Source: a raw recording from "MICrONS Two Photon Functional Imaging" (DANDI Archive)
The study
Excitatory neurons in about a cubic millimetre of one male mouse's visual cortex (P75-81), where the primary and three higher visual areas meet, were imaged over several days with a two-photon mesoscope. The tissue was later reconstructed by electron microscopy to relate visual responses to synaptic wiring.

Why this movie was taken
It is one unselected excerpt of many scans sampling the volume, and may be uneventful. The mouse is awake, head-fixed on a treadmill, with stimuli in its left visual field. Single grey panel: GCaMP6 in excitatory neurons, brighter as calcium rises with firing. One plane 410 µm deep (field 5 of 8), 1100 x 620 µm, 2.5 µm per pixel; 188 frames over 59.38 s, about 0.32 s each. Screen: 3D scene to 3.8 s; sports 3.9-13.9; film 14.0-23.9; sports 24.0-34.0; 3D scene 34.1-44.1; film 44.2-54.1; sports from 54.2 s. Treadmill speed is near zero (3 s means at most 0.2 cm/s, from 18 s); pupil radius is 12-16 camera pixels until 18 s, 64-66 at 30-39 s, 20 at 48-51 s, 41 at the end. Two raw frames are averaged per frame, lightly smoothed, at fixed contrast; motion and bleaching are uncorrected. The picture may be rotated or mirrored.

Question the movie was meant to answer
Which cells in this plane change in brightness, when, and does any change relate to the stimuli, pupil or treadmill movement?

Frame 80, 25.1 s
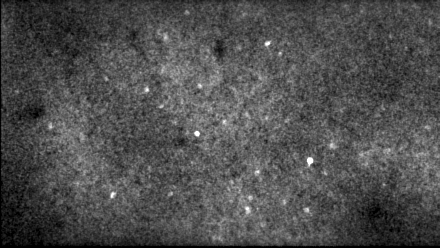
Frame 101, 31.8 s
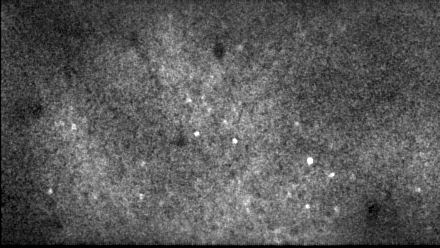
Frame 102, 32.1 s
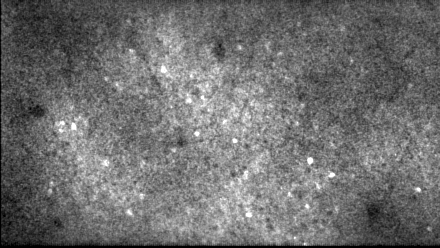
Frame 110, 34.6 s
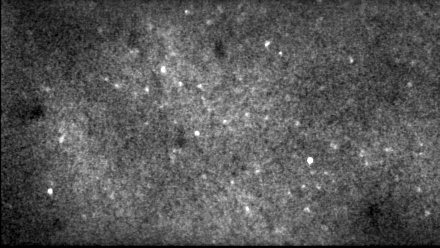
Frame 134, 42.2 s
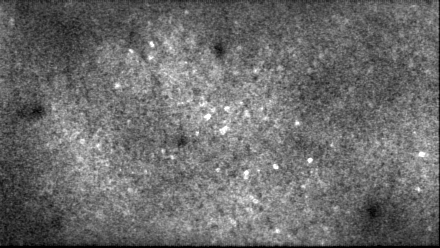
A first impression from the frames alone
A recurring set of neurons stays recognisable through the wide-pupil period while other active sets rotate. Seen: besides the two persistent cells in the notes, a dimmer cell to the upper right of the central-gap cell and a cell low in the below-centre group are found at the same places in nearly every sampled close-up from 25.1 to 40.6 s, through the lows near 30 and 37 s. The cell right of the upper vessel gap and the lower-left cell recur in this period too. Surges before 20 s and after 42 s use sets that change within seconds. This goes beyond pupil correlation of single cells: membership itself seems to turn over more slowly. Inference: arousal may hold a subset near threshold, giving a stable ensemble under the shared fluctuations. Confounds are a focal plane held slightly off its earlier depth, and one dilation only.

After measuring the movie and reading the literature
Same few neurons stay lit during pupil dilation
In one of three movies with a wide pupil, seven mouse visual-cortex cells stayed bright or lit up again over 16 seconds while most others came and went as usual; the cause is untested, because the image texture changed together with the pupil, and two other wide-pupil movies did not show it.

Two tests would decide this, many dilations and an independent measure of depth, and neither can be run on these excerpts. The nearest available versions went against the reader's idea. In two of two other movies with wide pupils the active population did not persist (8 s correlation 0.01 and 0.10, against 0.67 here). Regressing out a depth proxy removed the stability in this movie, although that proxy is collinear with pupil and so not decisive.

The observation itself is sound. Seven of seven named cells are real spots at fixed positions, in frames registered to 0.2 px. Five of seven are active in 84-100 % of frames between 25 and 40.6 s. Two of seven rise twice; only one, right of the vessel gap, falls nearly to baseline in between, and one below centre is weak until 35 s. Population vectors nine seconds apart correlate at 0.69 here, against 0.10 before and -0.08 after.

What it means is narrower. Without the seven cells, overlap of active cells over one to three seconds is the same in all three epochs, so the rest of the population rotates at its usual pace. Centring cells within the epoch removes the long plateau. The stable block is a few persistent cells plus a shared offset: a different set of cells is visible at 22-41 s. Recurrence between two surges beats chance among all 248 cells, but not among cells brighter in this period. Exceeding a circular-shift null is not special either, since three other movies do so slightly, one with a narrow pupil throughout.

Firing of the named cells is the likelier source of their brightness. Five of seven rise abruptly at different times from 21.0 to 25.4 s, and one switches nearly off and on. Against this, texture away from the cells tracks pupil at 0.93, and six of seven tested rises coincide with large texture steps. A small plane change therefore remains a serious rival; so does unresolved activity in the texture. Several onsets also lie near the clip change at 24.0 s. That arousal is the cause is not tested, and a near-threshold mechanism cannot be seen in calcium fluorescence. Averaging two frames cannot create a 16 s effect, but the excerpt, one dilation in one plane, could make a coincidence look like a rule.

The source supplies pupil data but, in the passages read, no such analysis. The nearest opened work, Rastermap (PMC11706777), already describes state-linked subsets repeating over seconds to tens of seconds. I rate this a single example of a known kind.

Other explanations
1. Mostly focal plane (about 25 %). For: texture-pupil r 0.93; texture steps at 6 of 7 rises; texture similarity 0.95 between 25-32 and 33-40.6 s but 0.79-0.83 to 0-18 s; regression abolishes the block. Against: staggered rises, vesselR off and on; the source gives under 10 um drift per scan, under 5 um in most, which does not exclude seconds-long excursions. The proxy is not pure depth: its pupil correlation elsewhere is 0.60, -0.88, -0.12, -0.28, and it follows mean brightness at 0.90 in one movie.
2. Arousal slows turnover of membership (about 7 %). For: lag correlations 0.69 against 0.10 and -0.08. Against: one dilation; same short-lag Jaccard; 0 of 2 other wide-pupil movies; within-epoch centring.
3. Stimulus as main cause (about 8 %). For: 4 of 7 cells rise between 23.8 and 25.4 s, around the clip start at 24.0 s. Against: intense rises at 21.0 s; second rises at 31.8-32.4 s fall within the same clip; several cells persist across the 34.1 s change. Eye position unavailable.
4. GCaMP6s decay or clipping alone: rejected for the set, since cells rise again and lag 9 s exceeds lag 5 s; clipping does flatten two plateaus.
5. Lateral motion, repeated frames, averaging of two frames (0.32 s, far shorter than the effect): rejected (inference).
6. Excerpting: one 59 s piece of one of eight planes holds a single full dilation, so chance coincidence of a stable epoch with dilation is not excluded.

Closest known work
Nearest, PMC11706777 (opened by keyword; Rastermap): two-photon spontaneous patterns over seconds to tens of seconds, many repeatable within that window, divided into running and sitting classes with different subsets active at different times. Same: state-linked subsets that repeat while others rotate. Differs: sensorimotor cortex, darkness, mouse free to run, no turnover rate by pupil. Left as new: only one stationary, visually stimulated example with lag correlations, confounded with plane.
PMC11136495 (opened by keyword): mesoscope; groups tied to walking, whisking or low arousal, transient or sustained, qualitatively similar with online z correction on or off. Differs: walking and whisking bouts, no lag-correlation comparison.
PMC6458908 (opened by keyword): infraslow firing largely determined by arousal; 65 % of units coherent with pupil at 0.03 Hz; cites positive and negative coupling in V1. Differs: electrophysiology, mainly prefrontal.
PMC11289260 (opened by keyword): V1 responses more sustained in locomotion, correlation structure stabilises faster; weak high-pupil stationary effects. Differs: sub-second, stimulus-locked.
PMC8376248 (opened by keyword): ensembles stable over weeks. PMC9512619 (opened by keyword): four response types to fidgets; little beyond the abstract obtained.

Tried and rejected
Shift and repeated frames: none. Lag correlation and Jaccard with and without the named cells. Dropping the 60 most active cells leaves lag 9 s at 0.34, a shared offset that within-epoch centring removes. Surge overlap 24-26.5 against 31-34.5 s: 12 cells, 4.7 expected of 248, p 0.0005, but 11.0 expected and p 0.4 when the pool is 97 cells brighter in 22-41 s; that pool is itself selected. Narrow and late epochs share 1 cell each, 3.3 and 1.1 expected of 248. Within the main movie, window pupil against stability rho 0.50; the same in other movies 0.52, -0.23, -0.09, -0.21. Matched 248-cell comparison: no repeat. Texture step at onsets: goes partly against pure activity. Not possible here: z-stack, eye position, face video, whole scan.

